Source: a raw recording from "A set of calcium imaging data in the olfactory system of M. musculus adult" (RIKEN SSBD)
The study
In vivo two-photon GCaMP imaging of the adult mouse olfactory system, from sensory neurons to mitral/tufted cells, comparing activity during nasal airflow and during odors at several dilutions.

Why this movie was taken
It is one recording of many, not chosen for what it shows, and may be uneventful. It is the benzaldehyde 1:2000 trial (odor and dilution inferred from the file label 'bz2000'); the same series includes trials with increased nasal airflow. The target is olfactory bulb glomeruli (mitral/tufted cell dendrites, inferred; none are labelled in the frames). GCaMP brightens when calcium rises; the variant is not recorded. Artificial sniffing, one cycle per 0.6 s (inferred). Both panels show the same 441 x 24 µm strip. Top: gray fluorescence, lightly smoothed. Bottom: dF/F against the mean of 36-41 s, 4 µm blur, detector offset not subtracted: black no change, red +30%, yellow +80%, white +150% or more, blue -25%, cyan -50%. 275 frames, 0.102 s apart, each the mean of 3 scans, cover 36.0-63.9 s of a 70 s recording. Stimulus times are not recorded; onset near 43 s is inferred from other sampled trials, and the end is unknown. No motion or bleaching correction, so shifts can mimic signal.

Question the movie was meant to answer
Does calcium signal in the strip change around odor delivery, and if so where, when and in which direction?

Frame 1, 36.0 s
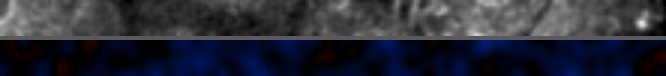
The strip probably crosses several glomeruli of the olfactory bulb, the balls of neuropil where sensory axons contact the apical tufts of mitral and tufted cells. Each glomerulus normally collects axons from sensory neurons expressing one odorant receptor. Their glutamate depolarizes the tufts, calcium enters through NMDA receptors and voltage-gated channels, and GCaMP brightens. Periglomerular and short-axon cells oppose this drive through GABA, so an odor can raise calcium in some glomeruli and lower it in others. Airflow alone can also matter, since many sensory neurons respond to mechanical force as well as to odor. The trial asks how benzaldehyde at 1:2000 alters activity already paced by artificial sniffing.

The tissue is now at rest, about 7 s before the inferred odor onset. Stretches of fine-textured, brighter neuropil flank a dimmer stretch that may be a gap between glomeruli or tissue with little indicator; thin dark lines are probably capillaries, and one compact bright spot could be a cell body or process. Calcium signal sits slightly below the reference mean along most of the strip, with only small, faint patches above it. Such a shallow, widespread dip could be one phase of sniff-locked activity, or noise or slight movement; a single frame cannot tell.

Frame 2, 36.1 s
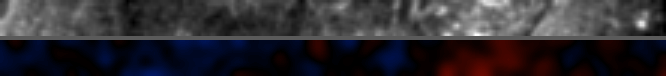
One glomerulus-sized patch of neuropil probably became active on its own within 0.1 s, well before the inferred odor onset. Calcium signal rises to about 7% above the mean across about 60-70 µm of the brighter neuropil, between the dim stretch and the compact bright spot, where it was about 3% below the mean a frame ago. The fluorescence itself brightens there while its fine texture and dark vessel-like line stay in place, which argues against sideways movement, though a small focal shift remains possible.

A rise confined to one patch fits a shared input: tufts within a glomerulus receive the same sensory axons and are coupled by gap junctions and glutamate spillover, so they tend to depolarize together. The drive could be airflow in the artificial sniff or a spontaneous burst, which external tufted cells are known to generate; only recurrence about every 0.6 s would favor the sniff. The rest of the strip stays near or slightly below baseline, so activity is not shared by the whole strip.

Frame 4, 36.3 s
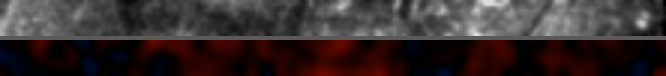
The patch that brightened first now looks like the leading part of a wider rise. Calcium signal in that patch climbs a little further, to 8-9% above the mean at 36.2 s, as the neuropil on both sides also rises to about 5%. By 36.3 s the first patch has fallen to about 3%, while the neuropil toward the dim stretch stays raised at about 7% and the rise reaches into the dim stretch itself, at about 4%. That stretch therefore probably holds some indicator-bearing processes, or receives out-of-focus light from active ones. The far end beyond it remains near baseline.

Staggered timing would fit glomeruli responding at different latencies within one sniff, as known from other bulb recordings, where receptor sensitivity and local inhibition set the delay. Direct spread between glomeruli is possible but not needed. The changes are below 10% and last only a few frames, so tissue pulsation or noise may still contribute.

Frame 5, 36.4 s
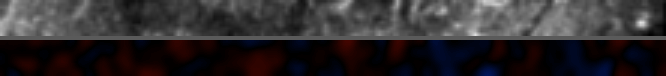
The brief rise is collapsing: calcium signal in the neuropil beside the dim stretch, the strongest part a frame ago, falls from about 7% to 1-2% above the mean within 0.1 s. Parts of the brighter neuropil closer to the compact bright spot now dip slightly below it. Only scattered, faint positive patches remain, several in the dim stretch.

Rise and fall together take roughly 0.3-0.4 s, short enough to fit inside one artificial sniff. If the signal is neural, the sensory drive has probably waned, with periglomerular GABA and presynaptic inhibition of the axon terminals helping to cut it short. The slight undershoot is too small and patchy to count as inhibition.

The fall is fast but does not rule out calcium. The leading patch took about 0.2 s to drop from its peak to the mean, and fast indicators such as GCaMP6f have been reported to decay in about 150 ms in cortical neurons [PMC7378796]; the variant here is unknown. A single cycle cannot show whether the latency differences between patches are real, since slight focal movement with pulse or breathing could produce some of this change. Recurrence at 0.6 s would support sniff locking.

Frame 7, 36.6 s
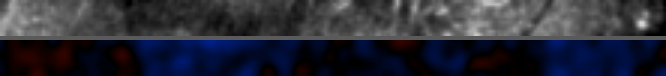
Most of the strip has now settled into a shallow trough, probably the quiet part between sniff-driven inputs if the signal is neural. Calcium signal first dips about 5-6% below the mean in the brighter neuropil and toward the compact bright spot. By 36.6 s that neuropil has nearly recovered, the dip has become broadest in the dim stretch at about 6%, and the tissue around the spot stays low. The neuropil at the far end, beyond the dim stretch, sits only 1-2% above the mean, no more than its frame-to-frame scatter, so it shows no convincing share in this cycle.

This resembles the widespread dip at 36.0 s, one inferred sniff cycle earlier, which is consistent with sniff locking, but a single return cannot establish it. The far end may simply lack airflow-responsive tufts. Active inhibition is not needed: input merely waning would lower calcium below an average that includes earlier peaks. In the dim stretch, little fluorescence makes small fluctuations or focal shifts look large, so that dip is the least secure.

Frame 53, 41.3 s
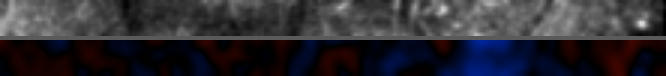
The bulb remains in its pre-odor state, with a small rhythmic signal that is very probably sniff-locked activity: calcium signal along most of the strip has risen and fallen every 0.6 s since the recording began, while resting fluorescence and the layout of neuropil, vessel-like line and bright spot have not visibly shifted. In the latest cycle, the signal climbs from a shallow trough first in the same patch of bright neuropil that led at 36.1 s. The dim stretch and the tissue near the bright spot peak about 0.1-0.2 s later, at 8-9% above the mean, while the leading patch is already falling; by 41.3 s it is about 7% below the mean.

This order holds in all nine cycles so far: after the leading patch, the tissue past the oblique vessel-like line and the neuropil beside the dim stretch peak about 0.1 s later and the dim stretch about 0.15 s later. Glomeruli probably receive airflow-driven input at different delays, through receptor mechanosensitivity or residual odor. Sideways tissue movement with the rhythm is under 0.1 µm, too little to create it, though movement in depth is not excluded. The far end shows no clear rhythm, so its sensory axons or tufts seem insensitive to this airflow.

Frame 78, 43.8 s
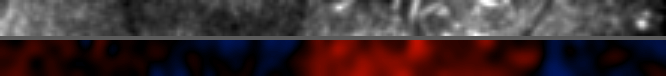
The bulb is probably receiving its first odor-bearing sniff: calcium signal jumps within 0.1 s across about 150 µm of bright neuropil, close to the inferred odor onset. One cycle earlier, the usual leading patch rose first, the dim stretch followed by about 0.2 s, and both subsided. The jump at 43.8 s comes about 0.5-0.6 s after that rise began, as expected for the next sniff.

What is new is the neuropil bordering the dim stretch, together with the branched processes at its other side. It stayed at or below the mean through the previous cycle, yet now rises to about 15%, while the leading patch reaches only about 8%, its ordinary pulse height. The fluorescence brightens with its texture in place, and the rise stops sharply at the dim stretch, favoring activated glomeruli over tissue movement. Benzaldehyde has probably recruited receptors that airflow alone barely drove here. One frame cannot show whether this persists; the slight dips in neighboring tissue are ordinary fluctuation.

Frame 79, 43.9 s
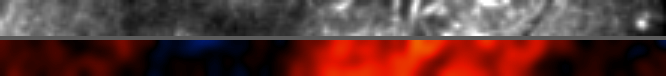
The odor response is building rather than ending as the earlier rhythmic rises did: mitral/tufted tufts in the bright neuropil probably keep depolarizing as more benzaldehyde-driven sensory axons release glutamate. Within 0.1 s, calcium signal there climbs from roughly 8-15% to 25-35% above the mean, clearly beyond the pre-odor peaks of under 10%. The neuropil next to the oblique vessel-like line, weakly raised a frame ago, catches up, while the strongest rise now lies mid-region, among the branched processes, no longer beside the dim stretch. Vessel-like lines and texture brighten in place, making sideways movement a poor explanation.

The active neuropil spans about 160 µm, more than one typical mouse glomerulus (median about 78 µm [PMC12686850]), so probably two or more share this drive with slightly different delays. GCaMP's own slow rise may also stretch the climb. The dim stretch stays at or slightly below the mean and the tissue around the bright spot is close to it, with no convincing surround inhibition. The far end, which had no clear sniff rhythm before, is already about 7% up, so recruitment is not confined to the bright neuropil.

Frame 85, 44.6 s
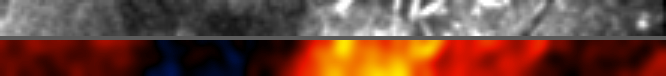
The active neuropil now separates into probable glomeruli with different odor responses. Beside the dim stretch, across about 65 µm, calcium signal climbs from roughly 30% to nearly 60% above the mean (70% in places), slowing near 44.2 s and rising again from 44.3 s without emptying. Each sniff's input probably arrives before calcium has cleared, so the responses add up; prolonged tuft firing or slow GCaMP decay could contribute.

The neighbor, reaching to the oblique vessel-like line, peaks at about 33% near 44.0 s, falls to about 15% by 44.3 s and rebounds to 25-27% by 44.5 s, close to one inferred sniff cycle after its first rise, so it pulses. Weaker receptor drive or stronger periglomerular and presynaptic inhibition could explain that. Between the two, a narrow wedge of branched processes, bounded by a dark vertical line and the slanted border, is as bright as the first (about 55%) but dips and rebounds with the neighbor, so it may belong to a third unit.

The far end reaches 11-12% and the strip edge beyond the bright spot about 15-17%, both rising within about 0.7 s of the onset: the odor response extends well beyond the bright neuropil. The dim stretch makes one last ordinary pulse at 44.2 s and returns to baseline.

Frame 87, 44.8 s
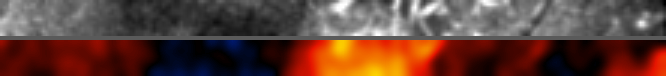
The two probable odor-responsive glomeruli are now in different states: one holds its calcium between sniffs while its neighbor lets it go. In the glomerulus beside the dim stretch, calcium signal slips only slightly, staying about 45-70% above the mean, so its tufts probably still receive strong axonal drive, with slow GCaMP decay helping to bridge the gap. The neighbor falls over 0.2 s from about 26% to 10%, ending its second pulse about one inferred sniff cycle after the first fell. The wedge of branched processes between them falls in the same 0.2 s, from about 55% to 40%, so it follows the neighbor's timing with a stronger drive. This strengthens the case for sniff-paced input, perhaps cut short by presynaptic inhibition.

Tissue beyond the compact bright spot rises instead, to 25% or more at the edge, as the neighbor fades. This continues a climb from 44.0 s and centers on a thin process beside the spot, so it looks like slower recruitment of one process or glomerulus rather than a late pulse. Opposite changes argue against a uniform brightness shift. The dim stretch dips slightly and more broadly; weak surround inhibition is possible, but its low fluorescence makes this insecure.

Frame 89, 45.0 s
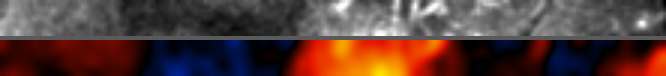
The weaker odor-responsive glomerulus has emptied its calcium between sniffs, while the one beside the dim stretch remains active. Calcium signal in the weaker one falls from about 10-15% to roughly the mean by 44.9 s and stays there at 45.0 s, so little carries over from its second pulse. The stronger glomerulus holds at about 45-75%, still ending at the same slanted border.

This contrast weakens my suggestion that slow GCaMP decay bridges the gap: its neighbor cleared in about 0.4 s, so continued axonal input or prolonged tuft firing is more likely, although larger calcium loads and different cells could slow clearance.

The tissue edge beyond the bright spot also stays raised. The dim stretch and the neuropil just past the oblique vessel-like line sit slightly below the mean; the dim stretch has stayed low for several frames, which is compatible with weak surround inhibition but resembles pre-odor troughs. A narrow raised band along that vessel probably reflects a small shift of its edge.

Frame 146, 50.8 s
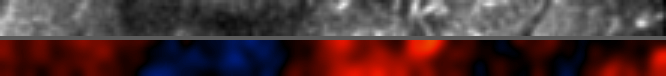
The odor response has shrunk but continues, and the stronger glomerulus now empties and refills within a sniff instead of holding its calcium. Beside the dim stretch, the cycle average has fallen from about 50% at 45 s to 29% by 46.7 s and 16% now, with each cycle running from about 9% at 50.4 s to 23% at 50.7 s. Sensory adaptation, presynaptic inhibition or a falling odor concentration could all weaken the drive. In mice, longer odor exposure reduces glomerular responses mainly through weaker peripheral input [PMC4585128]. Its trough supports continued input, rather than slow GCaMP decay alone, as the cause of the earlier plateau.

The weaker glomerulus keeps pulsing with little decline since 46 s, from near the mean at 50.3 s to about 15% at 50.5 s, fading as its neighbor peaks. The wedge of branched processes still swings between about 18% and 35% with that timing, so its high signal is sniff-driven.

The dim stretch stays about 5-7% low, and its own sniff pulse is less than half its pre-odor size. It sank over about the first second of the response while neighboring pulses persisted, which favors reduced input or inhibition over focal drift; vessel-like lines and spot have moved by less than 1 µm. The far end, 8-10% up since onset without pulsing, also looks like a tonic response rather than drift.

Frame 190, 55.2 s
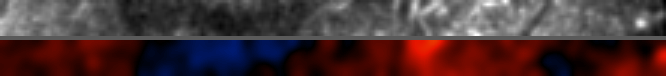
The odor response is weak but not over: every part of the strip that changed at the onset is still displaced in the same direction. In the stronger glomerulus, calcium signal now peaks at only about 14% at 54.7-54.8 s and empties to 3-4% by 55.1 s, so both its peak and its trough have fallen since 50.8 s. The weaker glomerulus peaks near 15% at 54.6-54.7 s, dips to about the mean by 55.1 s and refills at 55.2 s, about one sniff cycle later and again ahead of its neighbor; its pulses have hardly changed since 50 s. The wedge of branched processes still swings between about 13% and 30%, the strip edge stays 13-22% up and the far end 6-10%. Odor is therefore probably still present, and adaptation or a slowly falling concentration, different for each receptor, would explain the unequal decline.

The dim stretch remains about 5-7% low for most of the interval and briefly reaches the mean at 54.9-55.0 s before sinking again. Its reduced sniff pulse and its low baseline have lasted as long as its neighbors' response, so odor-linked suppression remains likelier than slow focal drift. In other mitral/tufted recordings, such suppression usually came with reduced glutamate input rather than clear lateral inhibition [PMC8059884].

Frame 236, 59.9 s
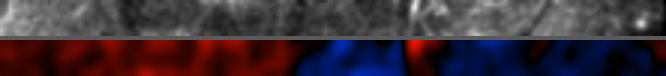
The odor drive has ended and the bulb has entered a different post-odor state. At 55.6-55.7 s calcium signal fell through the whole bright neuropil, and the pulse due in the weaker glomerulus near 55.9 s failed to appear. Such an abrupt, shared fall suggests odor removal rather than adaptation. Both responders then undershot: the weaker to about -15% by 56.3 s, the stronger to -14% by 57.0 s. The wedge dropped from nearly 30% to zero and slightly below, and the strip edge reached baseline by about 57 s.

Recovery differs between glomeruli. The weaker one regains its sniff pulses from 57 s and by 59.5 s swings around the mean. The stronger stays 6-10% low with little pulsing. The dim stretch instead climbs cycle by cycle, its peaks rising from about 2% at 56.2 s to 12% at 57.4 s and 21% at 59.7 s, and its pulses exceed their pre-odor size.

Suppression after excitation and rebound after inhibition, through granule or periglomerular cells or adapted sensory input, could produce this pair. The opposite changes meet at the old glomerular edge while landmarks stay put, though drift in depth cannot be excluded. One thin process beside the dark vertical line brightens separately from about 57.6 s, reaching about 25% without clear sniff pulses; an off-response is possible, as reported for about 3% of odor-responsive juxtaglomerular neurons [PMC3578271].

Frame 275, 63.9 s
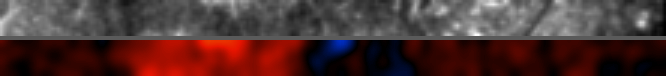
The dim stretch is holding its post-odor rise rather than extending it, and it probably is a glomerulus of its own. Its calcium signal has run at much the same level since about 60 s, with peaks of about 18-23% above the mean (20-21% at 63.4 and 63.9 s) and troughs near 7-10%, the last one shallower at about 13%. The far end has faded to about 4%. The raised tissue, about 110 µm across, therefore has a sharp edge on both sides, and it pulses as a unit with each sniff, which makes a gap unlikely.

The weaker responder pulses at its pre-odor size, peaking at 63.8 s, about 0.1 s ahead of the dim stretch, so sniff-driven input and its order along the strip have outlasted the odor response. The strongest responder stays about 7-8% low until 63.6 s, then comes within 2-3% of the mean at 63.8-63.9 s. Its reduced output may release the dim stretch from lateral inhibition; intrinsic rebound or changed sensory input could also raise it.

The thin process beside the dark vertical line has lost most of its excess signal over about 3 s. Texture in the dim stretch is nearly unchanged and vessel-like lines lie within 1 µm of their starting places, so sideways drift cannot account for a rise of this size; a change in depth is less likely but not excluded.

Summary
In the olfactory bulb, sensory axons drive mitral/tufted tufts within glomeruli, and each sniff renews that drive. From 36.0 s, calcium signal pulsed every 0.6 s, peaking below 10%, in the same order along the strip in all 13 cycles before the odor: consistent with airflow-paced input. At 43.8 s the bright neuropil brightened abruptly. The glomerulus beside the dim stretch averaged nearly 60% by 44.5 s; its neighbor peaked at 33% and emptied between sniffs; a narrow wedge of branched processes between them reached 55% while pulsing with the neighbor. The far end (about 12%) and a process at the strip edge (about 30%) rose within about a second. The dim stretch sank 5-7% below baseline and lost more than half of its sniff pulse.

The strongest response declined to about 10% by 55 s, while the neighbor's pulses hardly weakened after 46 s. All the bright neuropil then collapsed from 55.6 s, which suggests odor removal. Both responders undershot by about 15%. The neighbor recovered its pulses, the strongest responder stayed low, and the dim stretch climbed to a pulsing plateau averaging about 15% from 59.5 s to the end.

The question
Yes: calcium signal changes around odor delivery, with direction and timing that differ by place. It rises from 43.8 s across about 160 µm of bright neuropil, and more weakly at the far end and strip edge, and lasts about 12 s. The dim stretch falls during the response and rises after it, while the strongest responder becomes depressed.

The increases, their place and both transitions are clear. The decreases are small, and percentages are understated where resting fluorescence is low, but they are unlikely to be sideways drift: landmarks move by less than 1 µm. Change in depth is not excluded. No no-odor trial was available. In the increased-airflow trial of the same strip, the dim stretch rises to about 40% and then undershoots, the tissue past the oblique vessel-like line also reaches about 40%, and the branched wedge barely responds. Extra airflow alone would therefore not give this pattern, which supports an odor effect, though odor and timing are inferred.

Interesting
1. Neighboring probable glomeruli handle the same sniffs differently: one held calcium between sniffs at 44.6-45.0 s while the other emptied, and only the first adapted strongly. Receptor affinity or presynaptic inhibition could set this. I am confident of the contrast, not the cause. Imaging axon terminals and tufts together across dilutions, with GABA-B receptors blocked, would test it.

2. The dim stretch is strongly driven by airflow in the other trial, yet is suppressed during odor here and rebounds afterwards. Lateral inhibition followed by release is possible; so is odor reducing its sensory input, since suppressed mitral/tufted calcium usually came with reduced glutamate in other recordings [PMC8059884]. Confidence in the change is fairly high, in the mechanism low. Glutamate imaging in the same tufts and silencing of periglomerular or granule cells would separate them.

3. One thin process beside the dark vertical line falls to baseline with the odor response, then brightens alone to about 25% from 57.6 to about 60.5 s, without clear sniff pulses. An off-response in one cell is possible, as reported for a few percent of odor-responsive juxtaglomerular neurons [PMC3578271]; local displacement remains plausible from one trial. Volumetric imaging with varied odor duration would show whether it follows odor offset.

